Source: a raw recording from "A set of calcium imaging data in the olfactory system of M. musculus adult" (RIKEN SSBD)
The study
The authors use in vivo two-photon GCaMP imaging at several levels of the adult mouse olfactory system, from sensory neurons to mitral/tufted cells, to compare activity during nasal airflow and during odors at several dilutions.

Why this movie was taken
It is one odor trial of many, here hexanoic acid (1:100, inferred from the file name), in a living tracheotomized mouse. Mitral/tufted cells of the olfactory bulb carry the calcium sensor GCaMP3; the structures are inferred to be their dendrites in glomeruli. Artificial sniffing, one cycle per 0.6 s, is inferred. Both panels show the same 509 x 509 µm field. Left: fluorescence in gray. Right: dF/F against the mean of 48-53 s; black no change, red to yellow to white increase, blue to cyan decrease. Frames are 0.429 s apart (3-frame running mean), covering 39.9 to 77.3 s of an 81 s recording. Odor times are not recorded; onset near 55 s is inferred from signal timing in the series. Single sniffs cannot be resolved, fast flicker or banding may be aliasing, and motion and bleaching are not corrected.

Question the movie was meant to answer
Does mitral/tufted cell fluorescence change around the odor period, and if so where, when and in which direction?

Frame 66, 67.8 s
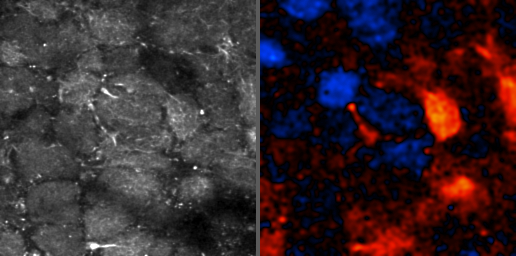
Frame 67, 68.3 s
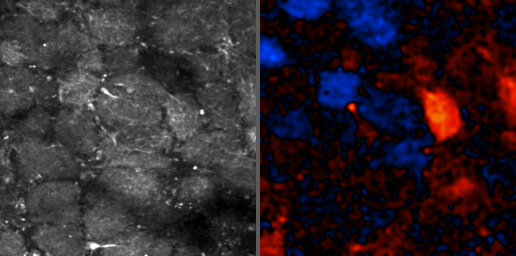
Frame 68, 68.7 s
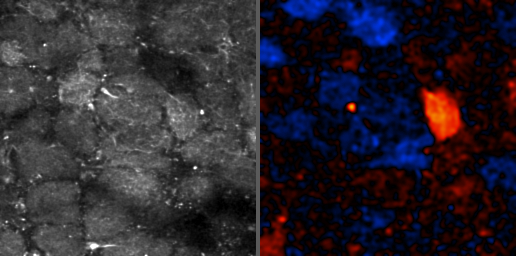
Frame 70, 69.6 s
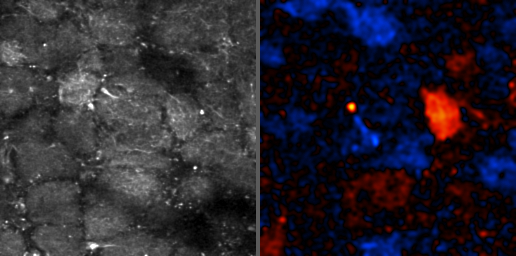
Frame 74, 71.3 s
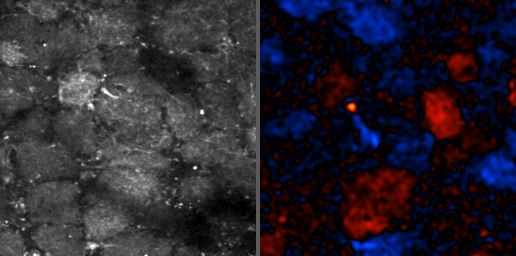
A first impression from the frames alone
A cell-sized structure fires a second time at odor offset while the process touching it falls below reference. Frames: the end is excited with the branched cell during odor, falls to about 32% by 67.8 s, then climbs to about 67% near 70.0 s and collapses by 72.6 s, while the adjoining process goes below reference. Calcium clearance or diffusion along one dendrite cannot produce this. The notes report the second rise in other trials. Inference: a separate juxtaglomerular or small tufted cell with an ON-OFF response, or an electrically separate compartment. Its offset rise coincides with the recovery of the adjacent densely labelled glomerulus, so both may share release from inhibition or returning airflow drive.

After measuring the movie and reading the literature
One tiny bulb spot fires twice per smell
In one mouse's olfactory bulb, one spot about one hundredth of a millimetre wide lit up after a smell began and again just after it ended, in three of three recordings, while the nerve fibre that seems to touch it went dark.

What cannot be tested comes first. There is one imaging plane, one odor, one odor duration and no stimulus or airflow trace, so whether the two structures are one cell, and what causes the second burst, stay open. One test I relied on earlier failed its control: the end and the process look independent before odor, but the end's own halves barely agree, so that result carries no weight.

The event itself is real, in one body and in three of three trials. A spot about 8-11 um wide at the corner of the densely labelled glomerulus, where a long process seems to end, brightens during odor, fades, brightens again as the odor responses around it collapse, and darkens within a few seconds. The second rise is 11-21 times the pre-odor variation. The process falls below reference in all three trials. Drift is at most 0.25 px, and 56-59 bright puncta nearby rise by no more than 0.07-0.23 while the spot rises 0.63-1.57. Frame averaging, blur and clipping cannot produce a second peak in one spot and not in its neighbour, though clipping makes some peaks lower bounds.

The first report needs one correction: the spot is not excited together with the branched cell but follows it by about half a second in two trials and one second in the third. Mixtures of process and glomerulus signals, even delayed ones, miss the offset burst, while the same fits predict another process site. So the spot carries its own signal. A separate neuron touching the tip is my preferred reading (about 65%). An isolated compartment (18%) or two stacked elements (14%) would also pass most of these tests, and the apparent continuity of the process speaks for the former.

The burst begins in the same frame as recovery of the suppressed glomerulus, in three of three, which fits release from inhibition. But the spot was excited while that glomerulus was suppressed, and its burst ends while the glomerulus stays near or above reference. The cause is therefore inference.

The source paper was not available. The nearest opened work, PMC3578271, shows that 3% of responding juxtaglomerular cells fire at offset. Mitral off-responses are occasional (PMC4219419), and ON and OFF groups of M/T glomeruli are nearly exclusive (PMC13066794). What is left as new is small: one body that does both.

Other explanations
1. Electrically or chemically separate compartment of the same cell (about 18%). For: apparent continuity. Against: 0.53-1.07 s onset lag and opposite offset direction in 3/3. Not excluded; only a z-stack could decide.

2. Two overlapping elements, one ON and one OFF, within the axial blur (about 14%). For: single plane, process tip enters this spot, and second-peak size varies independently of the first. Against: ON and OFF centroids within about 0.5 px and map correlation 0.93-0.98, weakened by clipping and by lateral blur comparable to the body.

3. Focus shift onto a static bright body (about 2%). Against: nearby puncta rise at most 0.07-0.23 against 0.63-1.57, drift at most 0.25 px, 3/3 repeats. Axial motion was not measured directly.

4. Bleed from the glomerulus (under 1%). Against: glomerulus edge at or below reference at the peak; signal gone by about 5 um from the centre.

5. Airflow step or extra odor pulse at offset. A possible cause, not an artefact; no traces. Strongly odor-driven structures fall at that time, against a general second pulse.

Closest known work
Nearest: PMC3578271 (opened), juxtaglomerular neurons in mouse bulb in vivo. Same: transient calcium rise at odor offset in single juxtaglomerular cells (3% of responders), verified with three durations; rebound firing in 4 of 7 inhibited cells. Differs: classes are ON, OFF or INHIBITED; passages read describe no cell excited at both onset and offset, nor a touching process going the other way.

- PMC4219419 (opened): off-responses occasional in mitral cells, rare in glomerular interneurons; no ON-OFF body described in the passage read.
- PMC13066794 (opened): M/T glomerular dendrites, awake; ON and OFF ensembles nearly exclusive and anticorrelated. Differs: glomerular scale.
- PMC6397952 (opened): M/T cells responding to concentration increments or decrements. Differs: one direction only, spikes.
- PMC3610170 (opened): offset responses from sniff bursts, awake. Differs: artificial sniffing inferred here.
- PMC8059884 (opened): diverse glutamate time courses at M/T dendrites; no ON-OFF excitation in the passages read.
- PMC6175855 (opened): diverse timing within one glomerular unit; no comparable offset burst in the passages read.
- PMC5719977 and PMC13379368: opened, nothing comparable found.

Left as new: one body with both an ON and an OFF rise.

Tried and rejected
- Pre-odor independence of end and process: withdrawn as evidence, because the end's top and bottom halves barely correlate. The checkerboard split (0.93-0.98) is inflated by smoothing.
- Focus proxy on nearby puncta: no matching change.
- Drift, glomerular bleed: rejected.
- Process signal, with or without delays: fails at offset while the control fit succeeds.
- Clipping: lowers peaks but cannot create a dip and rise; trial 3's second peak is unclipped. Half-maximum lags were replaced by threshold lags.
- Processing: the 3-frame mean and 4 um blur smooth time and space equally for end and process, so they cannot create a second peak or a lag between them. Scan position explains at most about 0.06 s (inference). The excerpt stops at 77.3 s, so late recovery of the process is unseen.
- Second peak amplitude: 1.14, 1.11, 0.74; whether the drop follows trial order is untested.

